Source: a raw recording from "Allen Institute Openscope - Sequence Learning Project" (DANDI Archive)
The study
Head-fixed mice on a running wheel passively watch three 2 s greyscale natural movie clips (A, B, C) while a multi-plane two-photon microscope images four visual cortical areas at two depths each. Random-order sessions come before and after training on the fixed sequence A-B-C. The study asks whether cortical neurons come to predict a learned sequence, and whether this is common to several areas.

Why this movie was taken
It is one of many recordings, not chosen for what it shows, so it may be uneventful. It is a random-order session (clips and grey screen) with 5 earlier training sessions on record. Awake female mouse 703102, 149 days old, Cux2-CreERT2;Camk2a-tTA;Ai93; anteromedial visual cortex (AM), 173 µm deep, 22 min into the session. GCaMP6f in upper-layer excitatory neurons brightens when a cell fires. Left: fluorescence, fixed contrast. Right: dF/F against each pixel's median in this clip, 0% (black) to +48% (white); flickering speckle is noise. 142 frames over 59.32 s, 4 raw frames averaged each; pixels 1.21 µm; motion-corrected, smoothed. Grey onsets: 12.8, 14.8, 22.8, 26.8, 30.8, 32.8, 38.8, 46.9, 54.9, 56.9, 58.9 s; clips fill the rest. Mean running speed is 0 throughout.

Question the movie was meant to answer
Which cells change in brightness, when, and does this relate to the clip or grey screen shown?

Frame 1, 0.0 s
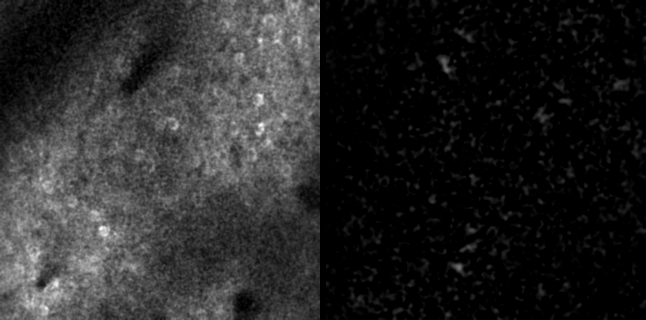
These are layer 2/3 excitatory neurons of AM, a higher visual area that receives input from primary visual cortex and other cortical and thalamic sources. When a neuron spikes, calcium enters through voltage-gated channels and binds GCaMP6f, which brightens within tens to hundreds of milliseconds and fades over roughly a second at most, so each flash is a smoothed report of recent firing. Several cells appear as rings because the indicator fills the cytoplasm but is largely kept out of the nucleus. The haze between them is probably neuropil: dendrites and axons of labelled cells, in and out of focus. Blood vessels carry no indicator and absorb light, which probably explains the dark streak and round gaps; the broad dark corner may be the shadow of a larger surface vessel.

The mouse is sitting still, and a clip is on the screen until the first grey at 12.8 s. The experiment can ask whether particular cells follow the clips, respond to grey, or fire independently of both. For now the population is nearly quiet: only a few faint patches rise above baseline and noise, and none is clearly a strongly firing soma. The brightest rings show almost no dF/F, so their brightness reflects indicator level or steady calcium rather than a burst now.

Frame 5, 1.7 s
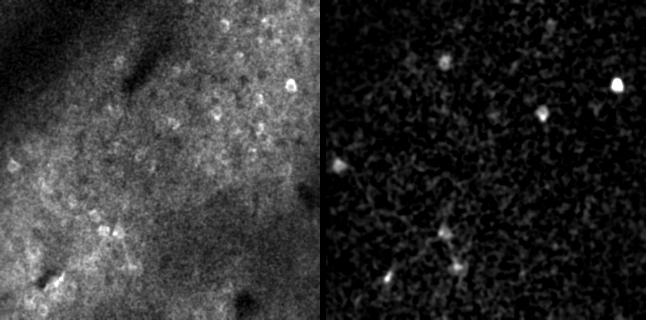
Two neurons fire in succession while clip B plays, ends and starts again. One in the middle of the field brightens by 0.4 s, about 1.6 s into the clip, stays strong at 0.8 s and is mostly faded by 1.3 s, as expected of a short spike burst followed by calcium clearance and GCaMP6f unbinding. A second, near the vessel-free edge, brightens by 1.3 s, 0.5 s after clip B restarts at 0.8 s, and remains bright at 1.7 s. The first therefore follows late content of B and the second early content, or neither; one occurrence each cannot show stimulus locking.

At 1.7 s roughly six more somata and short processes brighten together, about 0.9 s into the clip. The pattern of resting rings and vessels stays as constant as in other frames, so a small group firing together is the likelier reading; a slight change of depth could still flatter the faintest of them. A stationary wheel does not exclude a twitch or postural movement.

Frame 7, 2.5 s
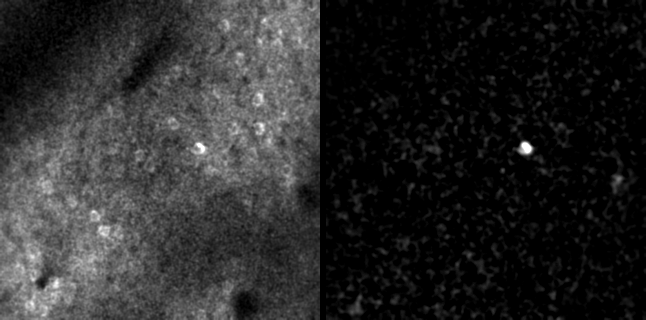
The same mid-field neuron that fired at 0.4 s now bursts again, at the same point in the same clip, while the population around it stays quiet. It is near baseline at 2.1 s and exceeds the dF/F scale by 2.5 s, 1.7 s into clip B; the earlier burst came 1.6 s into the previous B. Neighbouring rings are steady and only this soma brightens, which makes calcium entry far more likely than a focus change. Two bursts at one clip phase suggest that a late feature of B drives it, although two repeats are few and chance is still possible.

The group seen at 1.7 s fades together by 2.1 s: the cell near the edge and its ring-rich-region companion each fall to about half or less, and a soma above the lower vessels falls further. A drop of that size in 0.4 s fits calcium extrusion and GCaMP6f unbinding after a brief shared burst, so no loss of focus is needed to explain it.

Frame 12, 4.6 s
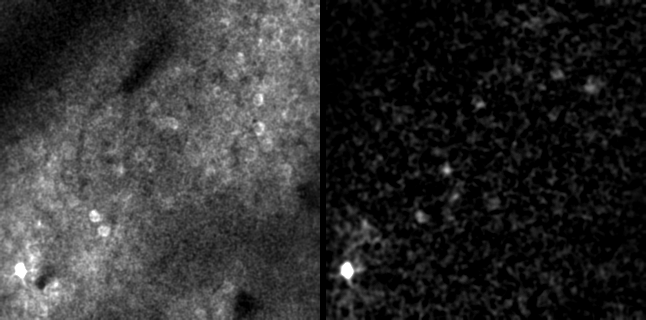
Clip B gives way to clip A at 2.8 s, and a different set of neurons takes over one by one. The mid-field neuron's calcium signal has gone by 3.4 s, leaving a nearly silent population. By 3.8 s, 1 s into A, one of two neighbouring ring-shaped neurons fires strongly and is brighter still at 4.2 s, probably because it kept spiking; by 4.6 s it has mostly decayed. Its partner a cell's width away does not change, which argues against a focus shift and shows that adjacent cells can act independently. A weaker neuron on the far side fades from 3.8 s.

By 4.6 s, 1.8 s into A, a soma beside the small vessel exceeds the dF/F scale, with short processes and haze around it, probably its dendrites or active neuropil, while a fainter soma brightens mid-way between it and the upper vessel.

The mid-field neuron, which fired late in both presentations of B, stays dark at the same phase of A. It follows neither clip timing nor a coming change of clip in general, so content of B is the best explanation so far.

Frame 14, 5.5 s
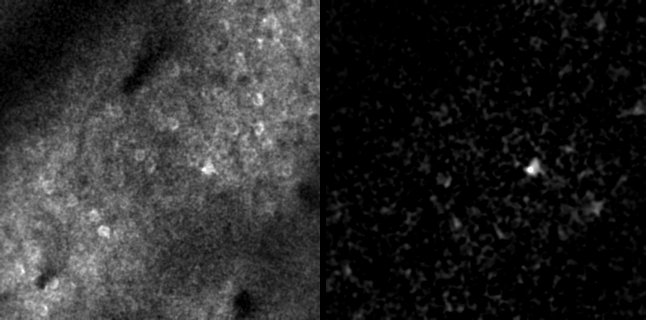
Firing passes to a different neuron as the vessel-side cell recovers. That cell exceeds the dF/F scale at 4.6 s, is smaller but still bright at 5.0 s, and is near baseline by 5.5 s. This suits a burst that ended around 4.6 to 5.0 s, followed by calcium extrusion and GCaMP6f unbinding. Its surrounding haze has already gone by 5.0 s; thin dendrites generally clear calcium faster than somata, though brief neuropil activity could also explain it. The remaining signal in the pair neuron also disappears.

A soma with a pyramid-like outline at the border of the ring-rich region is undetectable at 5.0 s and bright by 5.5 s, from new spiking, since the resting rings around it hold their pattern. Clip A restarted at 4.8 s, placing this cell about 0.7 s into the clip, a plausible delay for an early movie feature. It stayed almost dark at that point in the previous A, so if it responds to A it does not do so on every showing.

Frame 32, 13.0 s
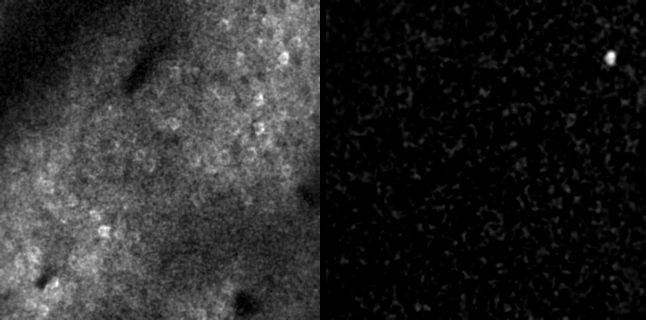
Clip A repeats three times and AM's neurons repeat a staggered order of firing. The pair neuron brightens about 1.1 s into the A that began at 4.8 s, and at 8.4 s, late in the next A, a mid-left soma and the vessel-side soma fire strongly together. In the A from 8.8 s the pair neuron exceeds the dF/F scale by 9.7 s and stays there to 10.9 s; at 10.1 s its branching dendrites light up, probably as backpropagating spikes carry calcium into them. At 10.5 s the mid-left and vessel-side somata join it again, 1.7 s into the clip. The adjacent partner never changes. Early pair-neuron firing and late vessel-side firing have now recurred in all four A clips, though strength varies, so these cells very probably follow clip A.

Clip C starts at 10.8 s, and a soma near the lower vessel fires at 11.4 s. At 12.6 s one neuron far from these exceeds the scale, already as strong as at 13.0 s; its burst thus began at about the end of C and probably before the grey at 12.8 s.

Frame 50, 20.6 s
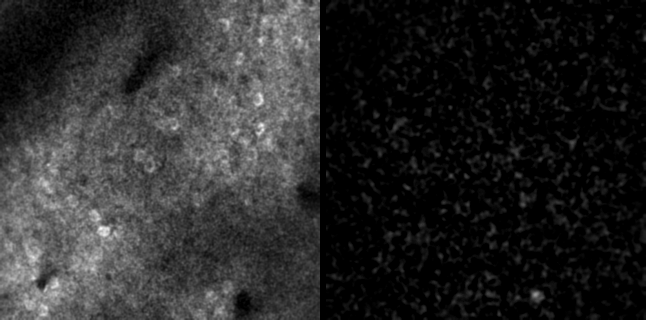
AM's upper-layer population falls almost silent through the grey period and stays sparse once clip C returns. The neuron active at 13.0 s falls to about a third by 13.5 s and almost to baseline by 13.9 s, an ordinary decay for GCaMP6f, then shows a small rise at 14.3 s that is gone by 14.7 s. It probably fired a few spikes again in the middle of grey.

With 2 s items, the 14.8 s onset continues an already grey screen, so the neuron's silence afterwards does not rule out a response to a clip ending.

A narrow profile is already at full strength at 16.4 s, in grey, and is declining as C begins at 16.8 s, so the clip did not start it. It brightens again at 19.8 s, within a clip, which points to firing unrelated to the screen. At 17.7 s, 0.9 s into C, the soma near the lower vessel that fired early in C at 11.4 s fires strongly again, and it rises weakly in the C from 18.8 s: a first sign that it follows clip C. By 20.6 s another soma beside that vessel fires weakly.

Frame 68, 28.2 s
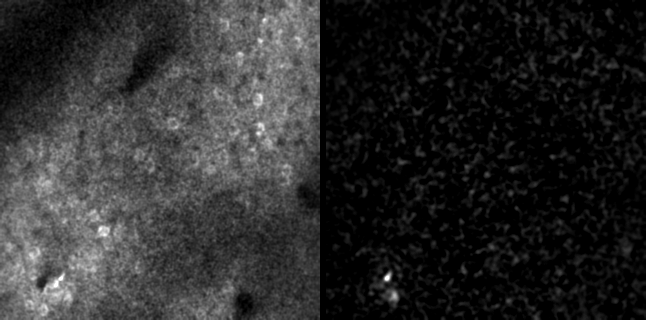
Clip A returns at 20.8 s after five other items, and its neurons fire again in the same order. At 21.9 s, 1.1 s into the clip, the pair neuron exceeds the dF/F scale and its branching dendrites light up, probably loaded with calcium as backpropagating spikes open voltage-gated channels; the adjacent bright ring does not change. It stays at the top of the scale to 22.7 s. The mid-left soma joins at 22.3 s and the vessel-side soma at 22.7 s, about 1.5 and 1.9 s into A, as before. Recurrence after a break makes clip-locked firing much more convincing than chance.

At 23.1 s, just after the 22.8 s grey onset, these cells are only fading. By 23.6 s a soma above them and the narrow profile are active in grey. In the C from 24.8 s, the lower-vessel soma fires at 25.7 s, 0.9 s in, and a soma beside the upper vessel at 26.5 s, 1.7 s in, the phase at which it was weakly active at 18.5 s.

From 27.3 to 28.2 s, in grey, another profile beside the small vessel stays bright, so firing does not require a clip.

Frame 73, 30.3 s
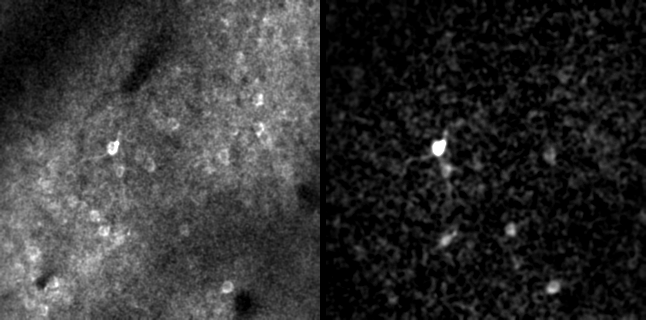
Clip A begins again at 28.8 s and AM's neurons answer weakly at first, then more strongly. The profile beside the small vessel has faded to about half by 28.6 s, still in grey, so the clip did not cause its decline. The pyramid-shaped soma brightens weakly at 29.4 s, 0.7 s into A, the pair neuron at 29.9 s, 1.1 s in, and the mid-left soma at 30.3 s, 1.5 s in. That is the same cells in the same order as in earlier showings of A, at reduced strength for the pair neuron; timing is kept while response size varies.

At 30.3 s a neuron just above the mid-left soma, at baseline 0.4 s earlier, far exceeds the dF/F scale and its thin dendrites light up, probably as backpropagating spikes carry calcium entry into them. A soma beside the lower vessel and two other profiles brighten moderately. The strong neuron was active late in one earlier A and in grey after another, but not in most showings, so its burst is less clearly tied to the clip.

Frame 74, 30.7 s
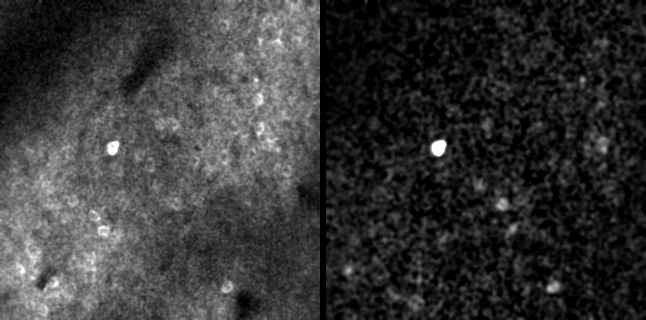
One neuron keeps firing as clip A ends, while most of its companions fade. Its soma exceeds the dF/F scale, and in the fluorescence itself it is somewhat brighter than at 30.3 s, so spiking probably continued rather than simply leaving calcium to clear. Its burst was under way by 30.3 s, so the grey onset at 30.8 s cannot have triggered it.

Its fine dendrites disappear within 0.4 s, while the mid-left soma below falls to about a third and the elongated profile beside the bright ring to less than half. Thin dendrites clear calcium quickly, and the somatic declines are ordinary for GCaMP6f after a short burst. The resting rings and vessels keep their pattern, so these cells probably did fire together at 30.3 s. The vessel-side soma now brightens moderately, 1.9 s into A, the phase at which it fired in every earlier showing of this clip. The soma beside the lower vessel stays active. The whole field is brighter than at any earlier time in the clip, perhaps from neuropil activity, though the recording cannot identify the cause.

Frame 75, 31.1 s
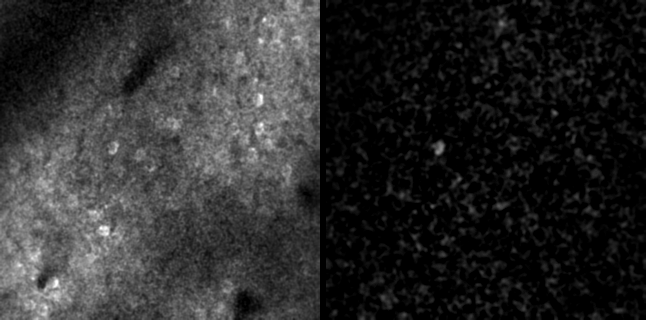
The strongly firing neuron is recovering, and AM's upper-layer population returns to near silence just after the grey onset at 30.8 s. Its soma exceeded the dF/F scale at 30.7 s and now keeps only a moderate signal, with its ring shape and dim nucleus visible again. A fall this large within 0.4 s suits a burst that had largely stopped by about 30.7 s, followed by calcium extrusion and GCaMP6f unbinding. Because firing may have ended before the clip did, the decline does not show that grey silenced the cell.

The vessel-side soma, active at the end of clip A, is already at noise level, and the soma beside the lower vessel and the weaker mid-field profiles fade with it. Brightness also drops across the whole field, perhaps because neuropil activity fell with the loss of the movie, though one coincidence cannot establish that. No neuron fires strongly in the first 0.3 s of grey, again giving no sign of a general clip-offset response.

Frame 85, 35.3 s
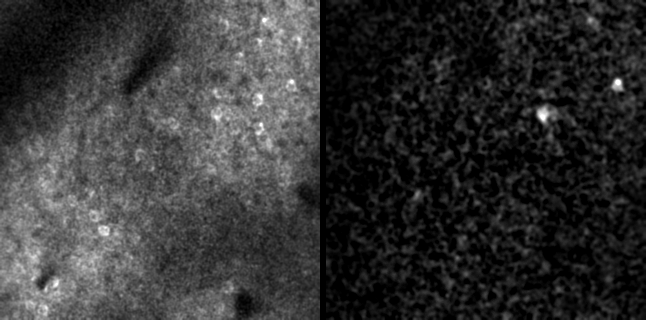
AM's neurons keep firing sparsely through the grey, then a set of neurons fires as clip B returns. A soma beside a lower vessel exceeds the dF/F scale at 31.6 s, 0.8 s after the 30.8 s grey onset, and is half faded at 32.0 s, when another in the ring-rich region peaks. Both are weak or gone by 32.4 s, so these bursts were brief and needed no movie. The 31.1 s neuron has also recovered, and the population is nearly silent by 34.1 s.

At 34.5 s, still in grey, thin processes light up beside a soma near the edge vessel, probably dendrites of one or more firing cells; they are gone by 34.9 s.

Clip B starts at 34.8 s. One ring-rich-region neuron brightens almost at once, at 34.9 s, and as it fades by 35.3 s two others are near the top of the dF/F scale, 0.5 s into the clip. These two also fired together in the first second of B at 1.7 s, and the early one was weakly active just after that B began. The repeat after 33 s favours responses to clip B over chance.

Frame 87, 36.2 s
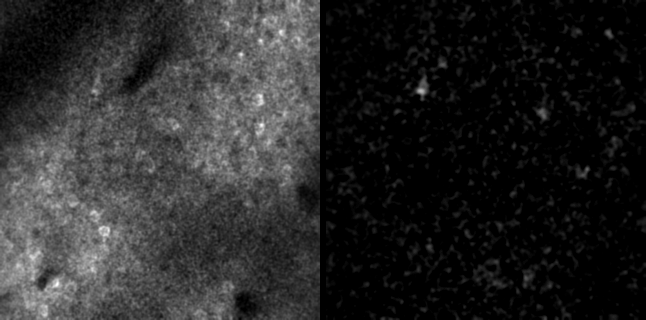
AM's neurons fire in a staggered order during clip B. The ring-rich-region soma active at 35.3 s keeps spiking and exceeds the dF/F scale by 35.8 s, about 1 s into the clip, while its companion toward the far edge is already fading and a third soma nearby has just become active. The first two followed the same course in the B that began at 0.8 s: the edge cell led by about 0.4 s and the ring-rich-region cell was bright at 0.9 s. A repeated order suggests that each follows a different moment of the movie. The third soma did not fire clearly in that earlier B, so its burst may be spontaneous.

By 36.2 s the first and third cells are weak and the second is at noise level. Resting rings look fainter too, but the pattern of rings and vessels is within its usual variation, so calcium clearance is a sufficient explanation. A soma with a short process appears near the edge vessel, probably from weak firing.

Brightness across the field drops with the movie still on, so its rise at 35.3 s was not a sustained response to the clip.

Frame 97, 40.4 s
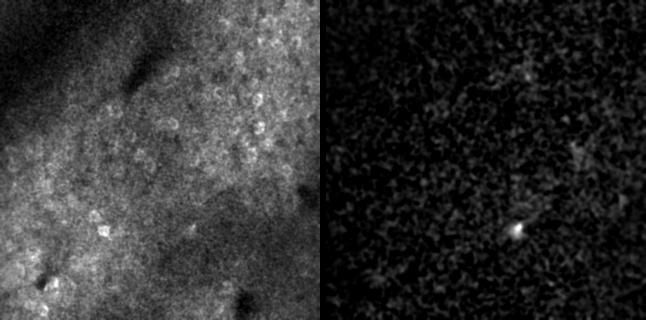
AM's neurons fire at fixed points of clips B and C, fall silent as grey begins, then one bursts in grey. By 36.6 s the mid-field neuron exceeds the dF/F scale, 1.8 s into clip B and before the change to C at 36.8 s; it fades through 37.0 and 37.4 s. It did the same near the end of both earlier showings of B, so this third burst strongly suggests a late feature of that clip drives it.

At 37.4 s, 0.6 s into C, the soma beside the lower vessel fires, as it did early in each previous C, and by 38.3 s, 1.5 s in, the ring-shaped neuron near the upper vessel fires, again at its usual late phase. Different cells thus mark successive parts of C. Only a faint remnant is left at 39.1 s.

No cell fires strongly after the 38.8 s grey onset, again arguing against a general clip-offset response. By 40.4 s, about 1.6 s into grey, a previously silent soma fires with a faint process extending from it, probably a dendrite carrying calcium. The field also brightens without a movie.

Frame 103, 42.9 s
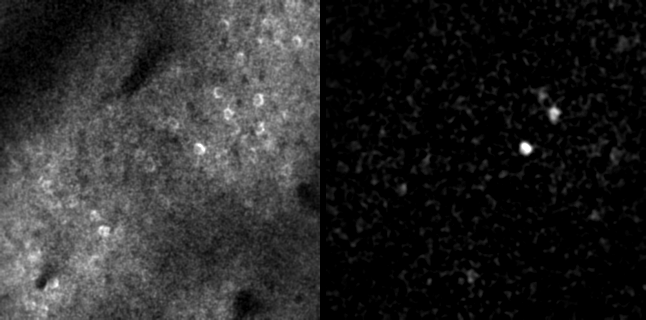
Clip B is shown twice from 40.8 s, and AM's B-responsive neurons fire in their usual places. The cell active in grey has fallen to half by 40.8 s and is gone by 41.2 s. The ring-rich-region soma that lit up at the start of B at 34.9 s is faint at 40.8 s and strong at 41.2 s, together with one above the lower vessels; both are near baseline by 41.7 s. Each frame averages about 0.4 s, so the faint signal at 40.8 s may already include the clip's first moments. At 42.1 s a soma beside the resting bright ring fires briefly while the ring stays unchanged.

By 42.5 s, 1.7 s into B, the mid-field neuron exceeds the dF/F scale for the fourth time at this phase, and it is still bright at 42.9 s, probably through continued spiking. Its burst precedes the change at 42.9 s, so the second B did not start it. At 42.9 s the ring-rich-region soma brightens again as B restarts, with its neighbours' pattern unchanged, which supports a fast response to the beginning of B.

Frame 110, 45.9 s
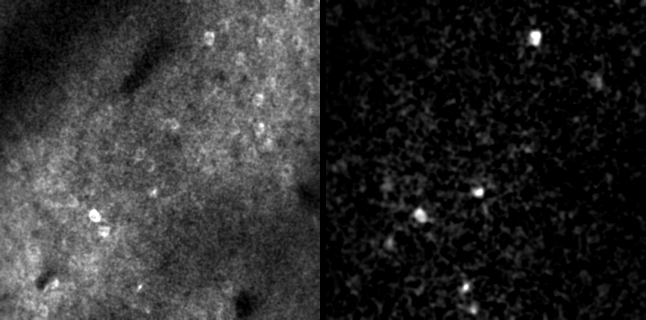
The mid-field neuron fires late in clip B for the fifth time in five showings, a clear case of clip-locked timing. Its 42.9 s signal is mostly gone by 43.3 s, a fall much like that after its earlier bursts and so consistent with normal GCaMP6f recovery. It again exceeds the dF/F scale by 44.6 s, 1.7 s into B, and decays through 45.4 s as clip A begins at 44.9 s. It has been silent late in every A and C so far, which argues against a general anticipation of clip changes. B has been followed by B, A and C, with the burst unchanged, so it seems to reflect what is in B rather than what comes next.

Other neurons fire around it in turn: at 43.8 s the ring-rich-region soma that follows about 0.9 s into B, at 44.2 and 44.6 s a second soma, and at 45.0 s one on the far side. At 45.9 s, 1 s into A, the pair neuron fires at its usual point while its partner stays unchanged, and an upper soma and several small profiles brighten with it.

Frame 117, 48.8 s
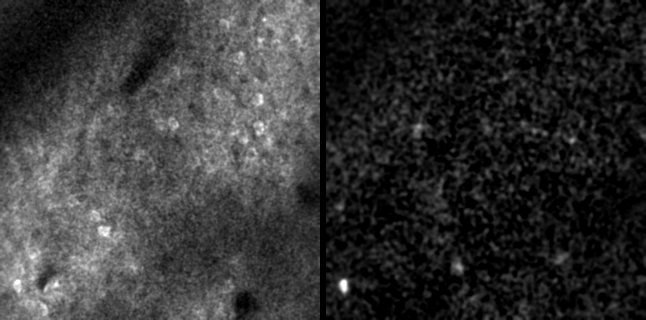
AM's firing stays brief and passes between cells across the change from clip A to grey. Most of the 45.9 s group drops almost to baseline by 46.3 s, leaving one small profile at about half strength, as GCaMP6f recovers from short bursts. This A is a weak one for its usual cells: the pair neuron fired, but the mid-left and vessel-side somata, which normally follow it, hardly do. By 46.7 s a soma beside the lower vessel and a narrow profile are bright; the profile also fired at 45.9 s and probably spiked again.

The mid-field neuron is silent late in this A, as in every earlier A; that fits selectivity for clip B and argues against a signal anticipating any transition.

At 47.1 s, about 0.2 s after grey onset, a ring-rich-region neuron fires strongly, its nucleus dark. It did not fire after earlier grey onsets, so a response to clip offset is unlikely to be regular. The population is nearly silent by 48.0 s. At 48.8 s a soma near the small vessel exceeds the dF/F scale about when clip A returns; it did not fire at earlier A onsets, so the clip probably did not drive it.

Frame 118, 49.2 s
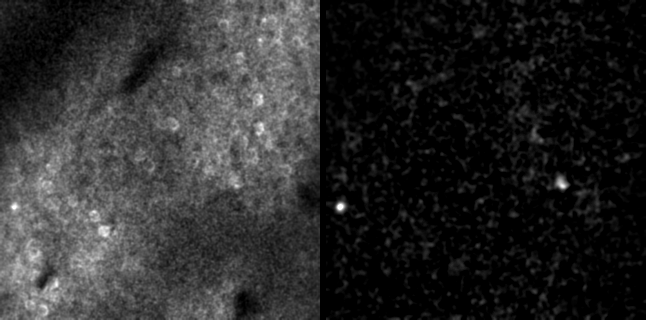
Two different AM neurons light up about 0.3 s after clip A returns, while the soma near the small vessel fades to noise. One is a compact profile near the tissue edge, now at the top of the dF/F scale. A faint signal sat at that spot at 48.8 s; because each frame averages about 0.4 s, that frame may already include the first moments of the clip, so its activity need not have begun in grey. It was also weakly active at the start of A at 2.9 and 21.0 s. The other, a soma at the lower border of the ring-rich region, was at noise level and is now strongly active; it too rose weakly early in some earlier showings of A. Both are therefore candidates for a fast but unreliable response to the beginning of this clip.

The soma near the small vessel falls from near the top of the scale to noise within 0.4 s. That is fast, but the resting rings and vessels keep their pattern, so a very short burst that ended early is more likely than loss of focus. Brightness across the field drops as the movie returns, so it does not track the clip.

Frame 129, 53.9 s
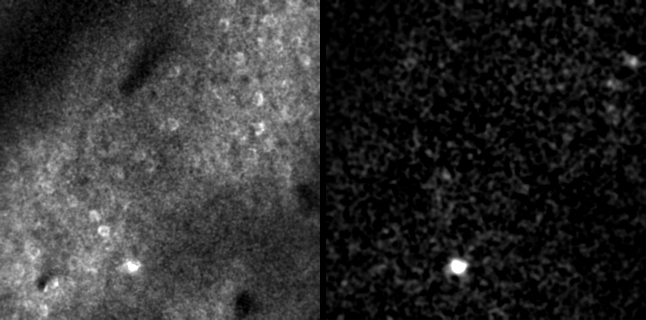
Clip A again draws out its ordered series of AM neurons, and clip B then draws out another. The pyramid-shaped soma fires at 49.6 s, 0.7 s into A. By 50.1 s, 1.2 s in, the pair neuron far exceeds the dF/F scale and its branching dendrites light up, probably because backpropagating spikes carry calcium into them; it is the same cell that burst at this phase at 21.9 s. Its partner ring stays steady. By 50.5 s, 1.6 s in, the vessel-side soma exceeds the scale, well before clip C begins at 50.9 s, so it too fires at its usual point in A. Both decay through 51.3 s, the pair neuron slowly, as expected after prolonged spiking.

Clip C evokes little this time, and near-silence follows at 52.2 s. At 53.0 s, as B starts at 52.9 s, the ring-rich-region neuron that marks the beginning of B fires, together with the soma near the small vessel that was active at 48.8 s. From 53.4 s a soma between the lower vessels exceeds the scale, and the far-edge cell that follows about 0.5 s into B is moderately active. By 53.9 s only the soma between the vessels remains strong.

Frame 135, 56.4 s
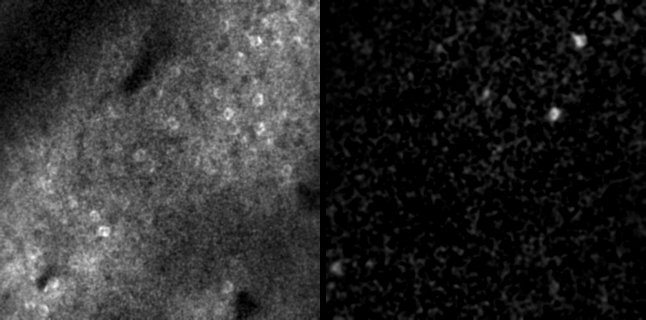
AM's upper-layer neurons finish clip B and keep passing activity on as the screen turns grey at 54.9 s. The soma between the lower vessels stays near the top of the dF/F scale until 54.3 s, falls to about half by 54.7 s and is weak at 55.1 s. Its decline starts while the clip is still on, so grey did not cause it; the gradual fall fits calcium extrusion and GCaMP6f unbinding after sustained firing.

By 54.7 s, 1.8 s into B, the mid-field neuron at the border of the ring-rich region exceeds the scale. It has now done so near the end of all six showings of B, whether B, A, C or grey came next, so it follows late content of the clip rather than the next item.

In grey, another mid-field neuron fires moderately at 55.5 s, its nucleus dark, and is back to noise by 56.0 s. By 56.4 s two ring-rich-region neurons brighten together, about 1.5 s after grey onset. One is the cell that marks the beginning of B, now firing without any clip, so internal activity can also drive a clip-responsive neuron.

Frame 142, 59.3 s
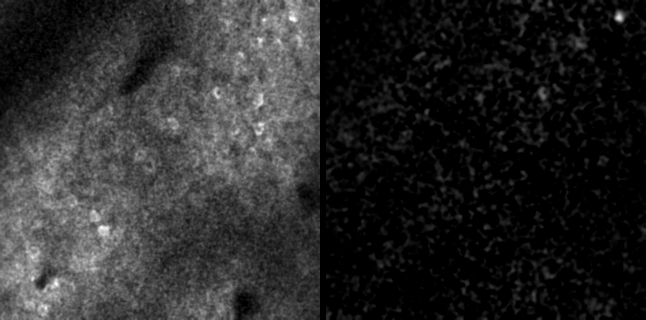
AM's upper-layer neurons fall nearly silent, then fire strongly again without a movie. The grey items at 54.9, 56.9 and 58.9 s form one continuous grey screen, so the last two onsets bring no visual change. Of the pair active at 56.4 s, one has faded almost to noise by 56.8 s and the other by 57.2 s.

By 58.5 s, a faintly active neuron at the far edge of the ring-rich region exceeds the dF/F scale, while a soma toward the upper vessel brightens moderately. A third, previously quiet, exceeds the scale at 58.9 s. These bursts come about 3.6 to 4 s into grey, so internal cortical activity drives them more plausibly than clip offset. By 59.3 s the edge neuron is still decaying, and the third has fallen to a weak signal, as after a brief burst. None of the cells that repeatedly followed clips A, B or C is strongly active here.

Overall, AM shows two kinds of sparse firing in this minute: particular neurons that return at a fixed moment of one clip, and isolated bursts, in clips and grey alike, with no visible link to the screen.

